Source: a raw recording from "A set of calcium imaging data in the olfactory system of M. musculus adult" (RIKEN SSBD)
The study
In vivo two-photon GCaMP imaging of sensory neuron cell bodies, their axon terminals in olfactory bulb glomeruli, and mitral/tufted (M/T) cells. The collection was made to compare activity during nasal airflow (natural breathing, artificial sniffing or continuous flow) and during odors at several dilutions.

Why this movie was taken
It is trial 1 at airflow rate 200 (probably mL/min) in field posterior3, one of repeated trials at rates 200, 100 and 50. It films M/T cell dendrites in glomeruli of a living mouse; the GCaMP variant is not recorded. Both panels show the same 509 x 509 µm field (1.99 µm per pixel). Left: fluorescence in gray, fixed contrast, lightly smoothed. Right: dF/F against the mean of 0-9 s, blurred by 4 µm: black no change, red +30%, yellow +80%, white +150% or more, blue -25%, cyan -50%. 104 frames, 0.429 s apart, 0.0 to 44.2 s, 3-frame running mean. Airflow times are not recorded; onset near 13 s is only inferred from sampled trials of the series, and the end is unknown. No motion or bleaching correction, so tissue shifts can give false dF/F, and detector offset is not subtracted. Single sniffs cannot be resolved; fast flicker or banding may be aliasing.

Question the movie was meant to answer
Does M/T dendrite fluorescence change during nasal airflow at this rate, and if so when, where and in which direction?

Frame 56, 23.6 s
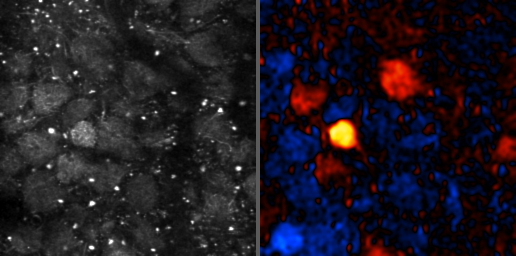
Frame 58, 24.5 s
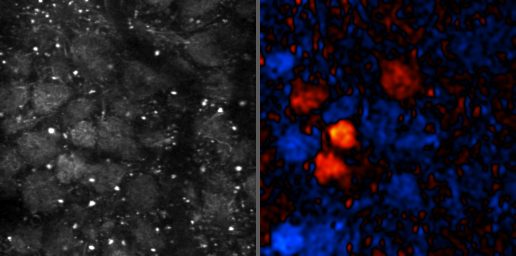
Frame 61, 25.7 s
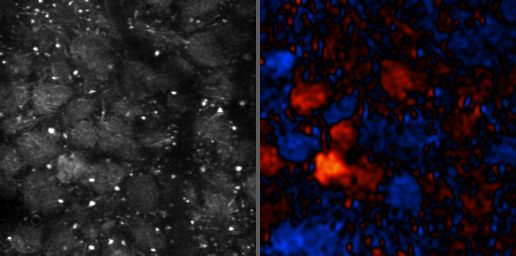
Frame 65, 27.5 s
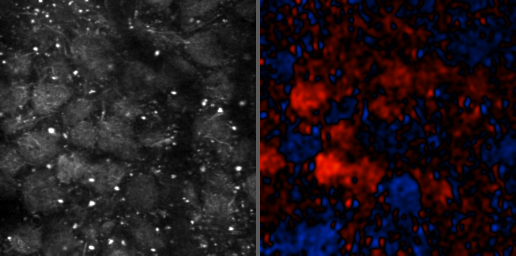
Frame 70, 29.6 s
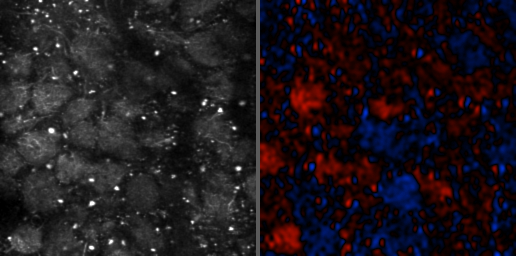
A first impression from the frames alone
M/T tufts that respond weakly to airflow onset respond strongly when the sustained response ends. Seen: this glomerulus is only weakly raised at 14.2-14.6 s and near baseline through most of the sustained phase. It goes from about 2% to 10% between 22.7 and 23.6 s, reaches about 35% at 25.7 s and fades by 29.6 s. Its other neighbour follows to about 10%. The rise begins at or just before the leader's steep fall. The notes report the same timing in all six compared trials, including those where the leader had already faded, which argues against release from the leader alone. Inference: these tufts signal airflow offset, through sensory neurons that respond to falling flow, rebound after hidden inhibition, or the first natural breaths after the flow stops. The background describes drive during airflow, not at its end.

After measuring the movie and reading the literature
One smell-map unit brightens when airflow apparently stops
In one mouse's smell centre, the output-cell dendrites of one unit change little when an air stimulus apparently begins but brighten strongly about ten seconds later, when it apparently ends, in six of six trials at three flow rates.

The test that would prove offset tuning, changing the duration of the flow, cannot be run on these files; nor are valve times, breathing or sensory input available. What follows is one glomerulus in one field, seen in six of six trials.

Mitral and tufted (M/T) cells send dendrites into glomeruli, each fed by one type of sensory neuron. Most glomeruli here brighten at about 13.7 s, when flow is thought to begin. The lobed one rises only 18-29% then, less than its surroundings (36-52%), so part of that may be out-of-focus light. It stays at baseline for about seven seconds, then climbs to 46-77% at 24.9-25.3 s. None of 186 unstimulated windows steps by more than 10%; these steps are 51-90%. Drift is small, bright spots are steady, trials have independent noise, and undivided fluorescence shows the same rise. The running mean blurs timing by about one frame, no more. The first reader understated the peak, and the second neighbour does not fit the title because it responds strongly at onset.

Is 23.3 s the end of the flow? At rate 200, sustained glomeruli fall fastest at 23.4-24.2 s in eight of nine cases, and two suppressed glomeruli begin to recover at 23.2-25.3 s in all twelve cases at all rates. Against this, at rates 100 and 50 most sustained responses have already faded, and seven of nine show no separate fall. A fixed ten-second delay from onset would give equally tight timing. I put offset locking at about 85%.

The mechanism is untested. Release from the adjoining leader alone is unlikely: in both rate-50 trials the leader had nearly faded, yet the response was as large or larger. Rebound through wider circuits is favoured slightly, because an edge glomerulus held 10-15% below baseline overshoots to 23-35%, and a strongly inhibited one also overshoots. But the lobe itself shows no lasting dip, and the brief dip after background subtraction depends on an arbitrary factor. Sensory neurons that respond to falling flow are possible, although the response does not grow with flow rate. Post-flow breaths (known to mimic offset responses) and a switching odor are not excluded.

The nearest work I opened shows juxtaglomerular neurons responding to the end of odors; fly mushroom bodies respond to the end of airflow. New here is an M/T glomerulus with its main response at the apparent end of nasal airflow. The probable source paper, whose Fig. 1E this file appears to supply, and one related airflow study could not be read, so absence from print is unproven.

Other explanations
1. Fixed long delay from onset (about 10%). For: one apparent duration; delay 10.07-10.29 s. Against: sustained glomeruli fall and suppressed ones recover at about the same time.
2. Release from the small leader alone (about 5%). For: at rate 200 the two cross at about 24 s. Against: at rate 50 (2 of 2 trials) the leader is only 0.11-0.20 above baseline, yet the OFF peak is 60-77%.
3. Rebound after inhibition hidden by low baseline or out-of-focus light (part of the 50%). For: subtracting 0.8 of the ring gives a brief negative value at 14.6 s in 6 of 6 trials (-0.04 to -0.33); two other glomeruli are suppressed and rebound. Against: the 0.8 factor is arbitrary, with 0.5 the value is only -0.07 to +0.09; no sustained dip; the strongly inhibited glomerulus overshoots 3-5 s later than the lobe and only to 8-28%.
4. First breaths or a sniff burst after flow stops (about 10%). For: documented in awake mice (PMC3610170); smaller late rises elsewhere. Against: near-identical timing in 6 of 6, median tile step only 0.04. Breathing not recorded; not excluded.
5. Odor, humidity or temperature change at line switching (about 10%): not testable.
6. Movement, focus, bleed-through, averaging or display (below 2%); leader bleed-through has the wrong sign.

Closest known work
Nearest: PMC3578271 (passages opened). Mouse juxtaglomerular neurons with OFF calcium responses to the end of an odor, proved by varying odor duration. Same: in vivo OFF signal in the glomerular layer. Differs: odor, interneuron cell bodies; here airflow and M/T dendrites, without the duration test. What is left as new: an M/T glomerulus with its main response at the apparent end of nasal airflow, at three rates.
PMC2603598 (passages opened): fly mushroom body responds to airflow on and off, with areas responding only to off. Differs: fly, antennal movement, higher centre.
PMC3610170 (passages opened): mouse M/T imaging; apparent offset responses from sniff bursts. Nearest rival account.
PMC8127944 (passages opened): M/T glomeruli and odor plumes; allows 1 s after the plume because inhibition can cause tufted-cell rebound.
PMC3027679 (passages opened): rat M/T activity under imposed nasal flow; no airflow-off response in passages read.
PMC12506969 (passages opened): interneuron calcium rises with airflow then returns to baseline; no offset response in passages read.
PMC13116878 (passages opened): airflow and basal maps.
PMC6596515 (Wu et al. 2017, airflow patterns in the bulb): not open, unchecked.

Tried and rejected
- Drift or focus: registered, bright spots flat.
- ROI selected on the effect: drawn in one trial, tested in five; 186 null windows and 870 tiles.
- Copied trials: noise nearly uncorrelated.
- dF/F or averaging artefact: absolute F and pixel median agree.
- Only one half of the lobed structure: all three parts rise, the bottom less.
- Response unique to this glomerulus: rejected. Other regions rise later and less, and one edge glomerulus rebounds from suppression.
- A separate fall of sustained glomeruli as an end marker at every rate: holds in 8 of 9 cases at rate 200, but in only 2 of 9 at rates 100 and 50.
- 200_4 and 100_4 not opened (limit of five). All ten searches used; no open report of airflow-off M/T glomeruli found.

